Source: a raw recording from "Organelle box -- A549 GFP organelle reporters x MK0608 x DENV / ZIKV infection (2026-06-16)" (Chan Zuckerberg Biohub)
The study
Live A549 human lung adenocarcinoma cells carrying one GFP organelle marker and one mCherry virus reporter are imaged every 6 h, with or without dengue or Zika virus, in DMSO vehicle or MK-0608, an inhibitor of viral genome replication. With this marker and reporter the wells are uninfected or Zika-infected, each with DMSO or drug.

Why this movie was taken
It is one of 16 fields of the Zika plus 30 µM MK-0608 well; fields of a well may overlap and are not independent replicates. Top left: GFP-G3BP1, a stress granule marker (maximum projection, perhaps not the cells' whole depth). Top right: label-free phase, one plane. Bottom left: mCherry pAL17, a Zika translocation sensor; from general knowledge, such sensors are anchored in the endoplasmic reticulum and move into the nucleus once cut by viral protease. Bottom right: merge, GFP green, mCherry magenta. Four frames, 0, 6, 12 and 18 h after the first; filming began a few hours after virus addition, dose not given. 0.353 µm per pixel. Gamma 0.7, fixed contrast; bright parts can saturate. Bleaching, drift and focus are uncorrected; cells can move, divide or detach unseen between frames.

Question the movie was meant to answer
With virus and drug both present, do the distributions of G3BP1 and the sensor change over 18 h, and in which cells?

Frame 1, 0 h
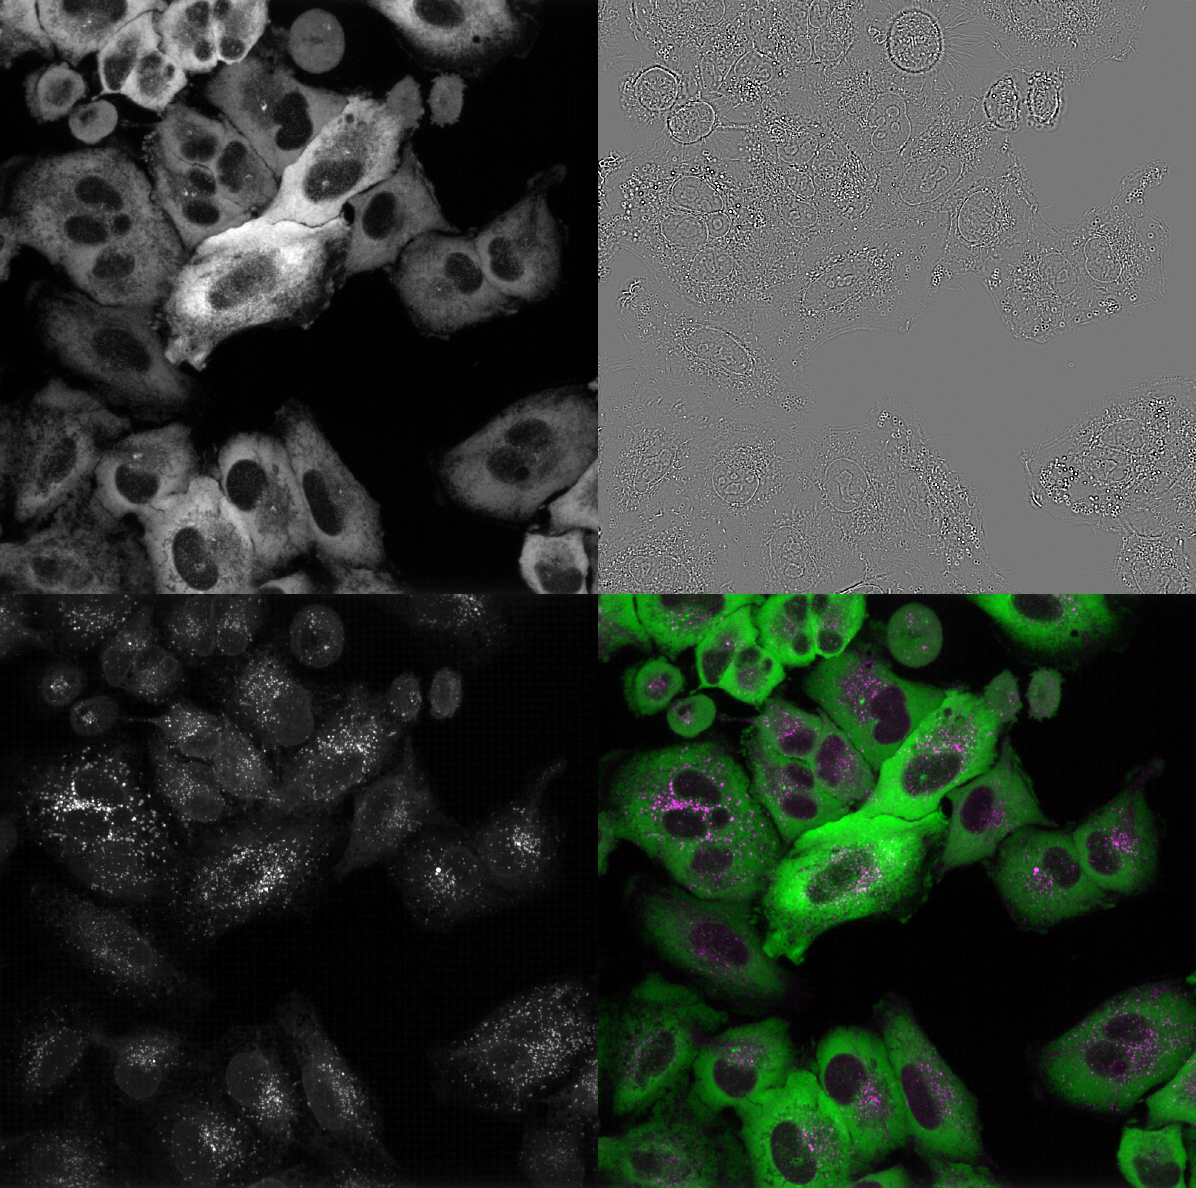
These A549 lung epithelial cells are not mounting a broad stress granule response at the start. G3BP1 is an RNA-binding protein that stays dissolved in the cytoplasm until stalled translation releases mRNA, when it helps condense that RNA into granules. Here GFP-G3BP1 fills the cytoplasm smoothly and is largely kept out of nuclei; the few small specks in some cells are too sparse to call a stress response. Its level varies severalfold between neighbours, probably from uneven reporter expression.

Zika translates its genome at the ER into a polyprotein that its NS2B-NS3 protease cuts. That protease should also free the sensor to enter the nucleus. MK-0608, a nucleoside analogue, should block genome copying and so limit protease, although incoming genomes can still be translated.

The pAL17 sensor is brightest in puncta clustered beside nuclei, over a fainter cytoplasmic haze that outlines many nuclear envelopes, as expected for ER anchoring. The puncta may be lysosomes or reporter aggregates; uninfected wells have them too, so they are not made by infection. A faint haze over nuclei is no stronger than in uninfected wells, so it is a baseline and not evidence of cleavage. Infection is not evident in any cell, though it is not excluded.

Most cells are spread, one large cell holds several nuclei, and some nuclei are already lobed. Of the few rounded cells, the largest has a central bar that excludes G3BP1 and is held by retraction fibres, so it is probably in metaphase.

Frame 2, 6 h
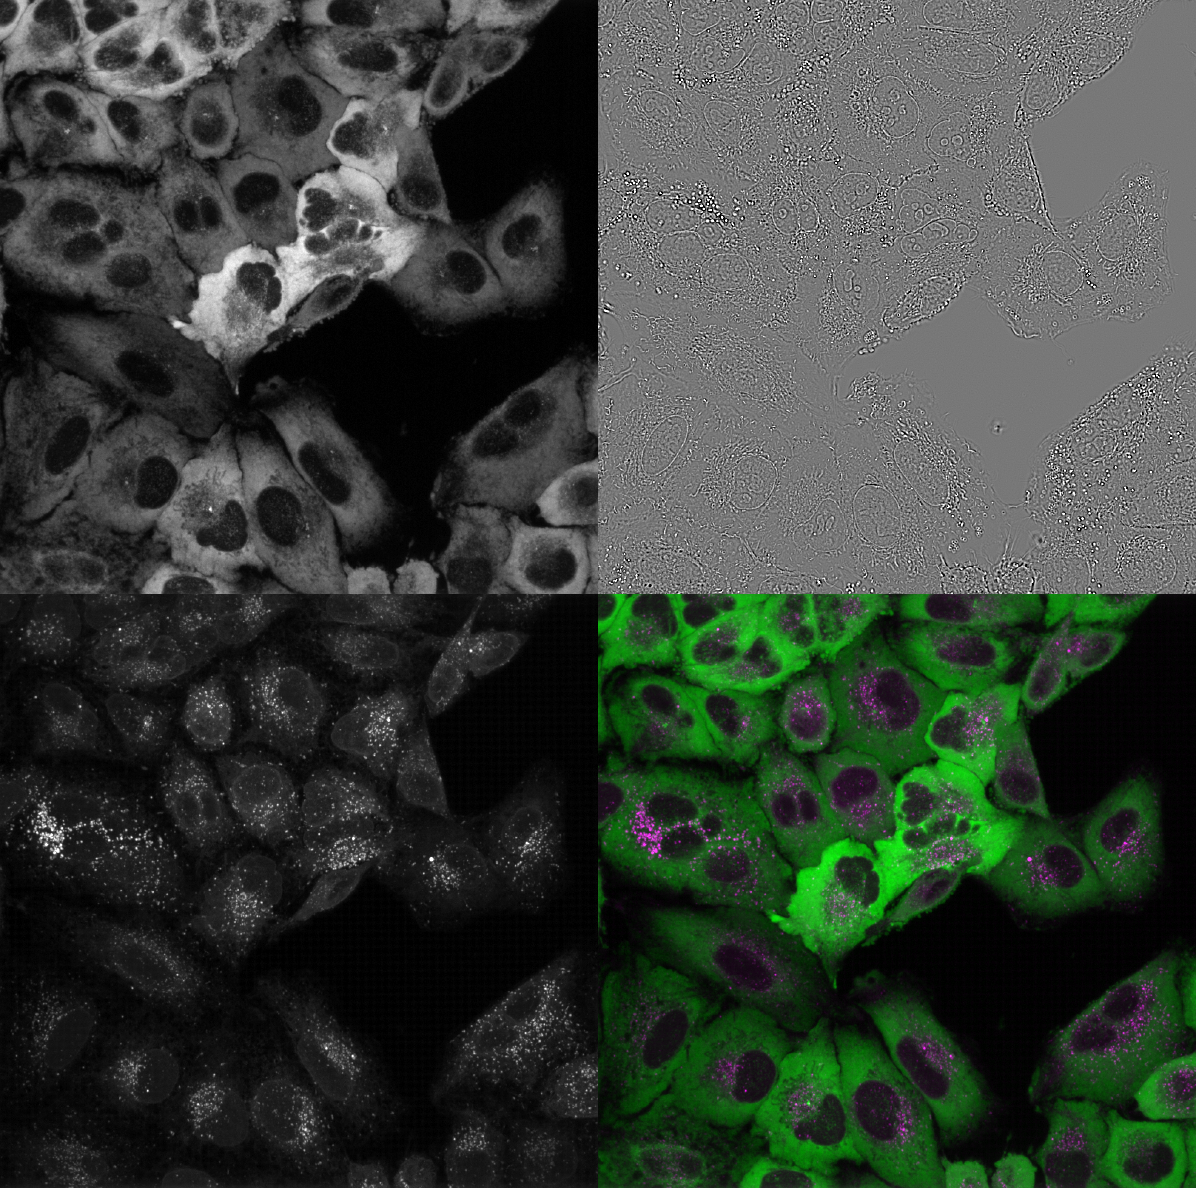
The cells have kept growing and moving rather than showing an infection response. The rounded cells near the top have given way to flat ones, which favours mitotic cells that divided and respread, though some may have detached. Spreading cells now nearly bridge part of the central gap.

Division probably also explains the clearest nuclear change. Two strongly GFP-G3BP1-expressing neighbours had oval nuclei; their place now holds what look like four such cells, each with a lobed nucleus or a chain of nuclear pieces, the middle two pressed together along a bright seam. Both parents probably divided unseen, and nuclear envelopes have re-formed around chromosomes that are not yet gathered into one smooth nucleus; the most fragmented cell may have missegregated some, and fusion or migration is possible. Lobed and multinucleate cells were present at the start and also occur in uninfected wells, with or without drug, so neither virus nor drug is needed to explain them.

G3BP1 stays diffuse, with isolated perinuclear specks but no granule burst. The sensor remains punctate, and its nuclear haze is no stronger than in uninfected wells, so protease activity is not evident. That fits blocked replication, but also low infection or too early a time: in a Zika field without drug, nuclear filling is still rare and only one cell has an obvious granule burst at this time.

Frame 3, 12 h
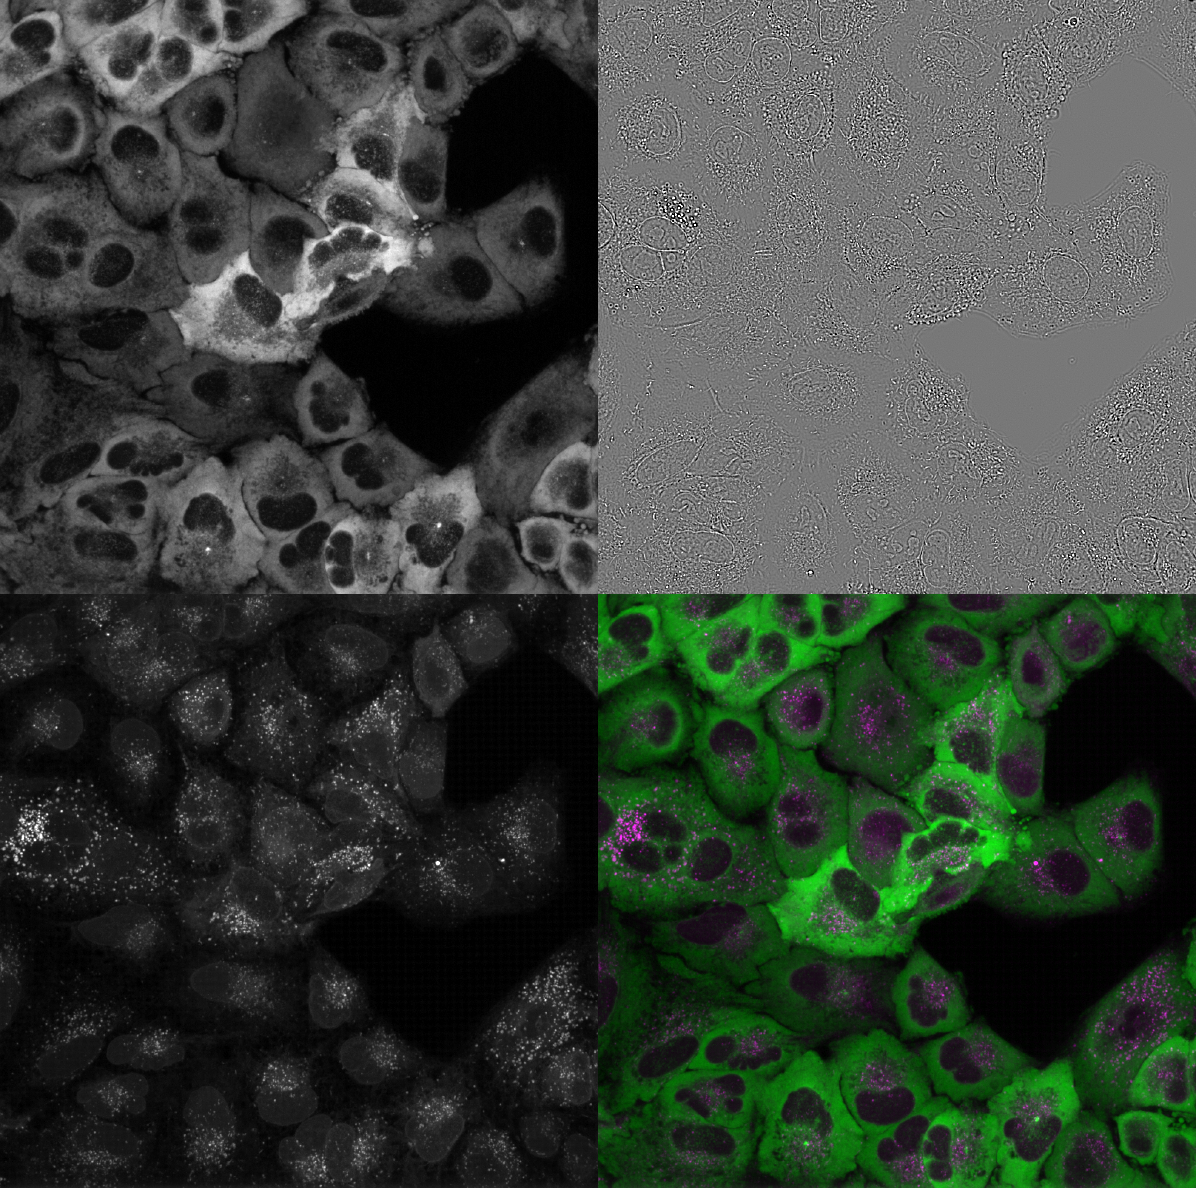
The cells are mainly dividing and closing the gap, with no clear sign of infection. Where one elongated cell with an oval nucleus bordered the gap, two smaller cells with lobed nuclei now lie, probably its daughters. Other lobed or fragmented nuclei have appeared below, suggesting incomplete nuclear reassembly after mitosis. Meanwhile, three of the four strong G3BP1 expressors now have smooth, rounded nuclei and only one keeps a lobed chain, so much of this lobing seems to be a stage that resolves within hours, if these are the same cells.

One upper cell has lost its nuclear shadow: G3BP1 spreads throughout it, the sensor's nuclear rim is gone and no nuclear outline shows in phase. Its envelope has probably broken down for mitosis.

Elsewhere G3BP1 stays dissolved. The single bright specks beside a few nuclei also occur in uninfected cells; they are not a dispersed stress granule response and may be centrosome-associated. The sensor remains mostly in puncta. Some nuclei, mainly in the lower cells and in one cell beside the upper gap, are slightly brighter than their cytoplasm; this could be the first cleavage, but strong filling is no commoner than in uninfected wells. A Zika field without drug already has filled nuclei in about a third of measured cells, and many cells with granules, so infection here is at least later or weaker.

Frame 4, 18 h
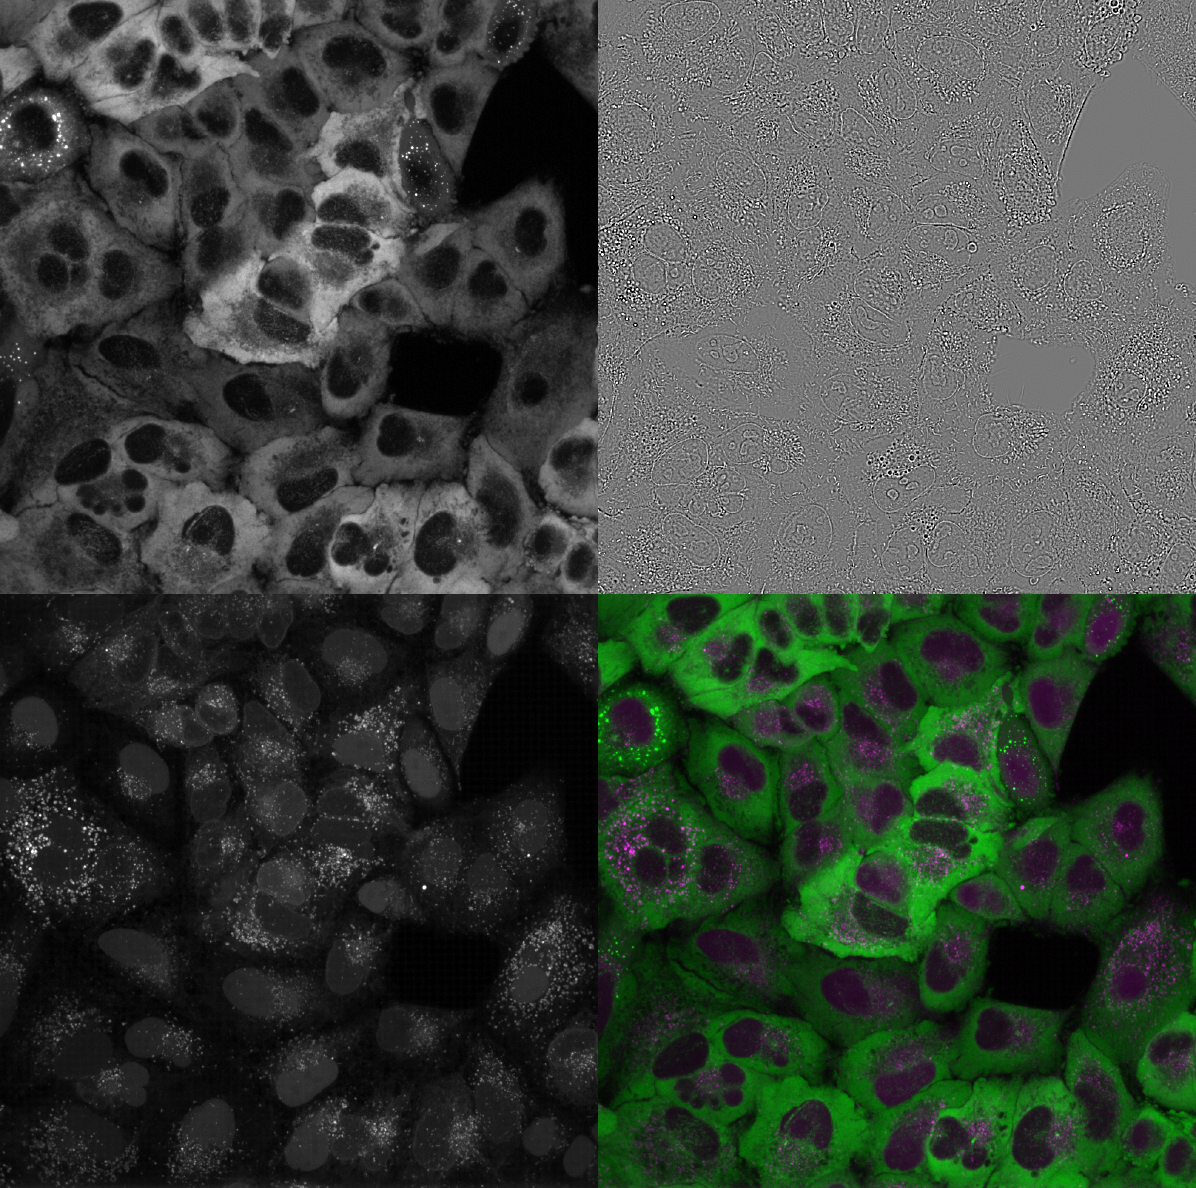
A few cells have now condensed G3BP1 into stress granules, the first such response in this field. The clearest is a cell at the left, smooth at 12 h, whose nucleus is ringed by bright droplets; another borders the upper gap, a third lies near the top, and a cell at the left edge shows several. In the first three the sensor fills the nucleus evenly while perinuclear puncta remain. Nuclear sensor roughly doubled in the left cell, and the cell beside the gap, probably already slightly filled at 12 h, brightened further. In the edge cell, the visible part of the nucleus is only slightly brighter.

Nuclear filling is wider than the granules: about a third of measured nuclei are now clearly filled, against almost none at 12 h, while the haze around them has not risen. Uninfected wells, with or without drug, show neither this filling nor granule-filled cells, whereas Zika without drug shows both, more strongly and by 12 h. So the likeliest cause is viral protease from Zika that escaped or outlasted the drug, with cleavage often preceding granules. Simple leakage or rising expression fits poorly. In infected A549 cells PKR phosphorylates eIF2α late, although bulk translation continued with Zika (PMC10653888), so the same pathway may be condensing G3BP1 here.

Most cells keep G3BP1 dissolved and have joined across the central gap, leaving a small hole. The cell without a nuclear shadow has given way to two cells with one nucleus each, supporting mitosis. Some fragmented nuclei persist, so not all lobing is transient.

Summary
In this system, G3BP1 reports translational stress by condensing into granules, while the sensor should enter nuclei once Zika protease cuts it. MK-0608 should limit both by blocking genome copying. From 0 to 12 h, the A549 cells mainly spread and divided: rounded cells gave way to flat ones, two strong G3BP1 expressors probably became four, and a cell that had lost its nuclear outline at 12 h was replaced by two. G3BP1 stayed dissolved apart from isolated specks, and the sensor stayed in puncta and an ER-like haze. By 18 h cells had joined across the central space, leaving a small hole. About four cells now held many G3BP1 granules, and about a third of measured nuclei, up from almost none, were filled with sensor. Uninfected fields with or without drug showed neither change, and a Zika field without drug showed both earlier and more strongly. Zika that escaped or outlasted the drug is therefore the likeliest cause, though virus was not measured directly. Most of the layer stayed attached, without widespread rounding or loss.

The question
Yes, both distributions change, but late and in different numbers of cells. G3BP1 redistributes only at 18 h and in few cells: one at the left, one beside the upper gap, one near the top and one at the left edge. The first three also have evenly filled nuclei, with perinuclear puncta remaining; the edge cell's visible nucleus is only slightly brighter. Sensor enters many more nuclei, in about 31% of measured cells at 18 h against 4% at 12 h, mostly in cells without granules. Uninfected fields stay at 0 to 5% at 18 h, arguing against leakage, rising expression or the drug itself. A second field of this well behaves alike (11% at 12 h, 46% at 18 h). A Zika field without drug reaches 30% at 12 h and 61% at 18 h, with granules in many cells. This fits replication that the drug delays or weakens without stopping it. In Vero cells the same compound acts at the onset of viral RNA synthesis, about 10 to 12 h after infection (PMC4862633). One well per condition and few fields cannot measure efficacy.

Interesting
1. Sensor fills many nuclei whose cells have no granules, and one granule cell probably had slight filling 6 h earlier. Protease may therefore act before the stress response, as expected if eIF2α phosphorylation comes late in infected A549 cells (PMC10653888). Granules also form in cells with modest G3BP1 while the strongest expressors stay smooth; excess G3BP1 alone can drive granules (PMC13036192), so an upstream trigger probably matters more here. Confidence is moderate, from few cells. Staining for phospho-eIF2α and double-stranded RNA, with PKR knockout and faster imaging, would test this.

2. Lobed or fragmented nuclei are present at 0 h and more appear after apparent divisions. Three of four bright probable daughters have smooth nuclei by 12 h, so much of the lobing is probably slow nuclear reassembly, while fragments that persist may reflect missegregation. Uninfected wells with and without drug have such nuclei, so this is largely a trait of the line; Zika without drug shows more strongly lobed nuclei at 12 and 18 h, so infection may add to it. Imaging DNA every few minutes in all four conditions would separate these.

3. The large multinucleate cell keeps unusually bright sensor puncta, which lie among its nuclei at 0 h, cluster to one side at 6 and 12 h, and spread around the nuclei by 18 h, while its nuclei stay unfilled. Puncta are also common in uninfected cells, so they do not report infection. They may be lysosomes storing degraded sensor; identity is a guess. LysoTracker, ER markers and lysosome inhibition would test it.

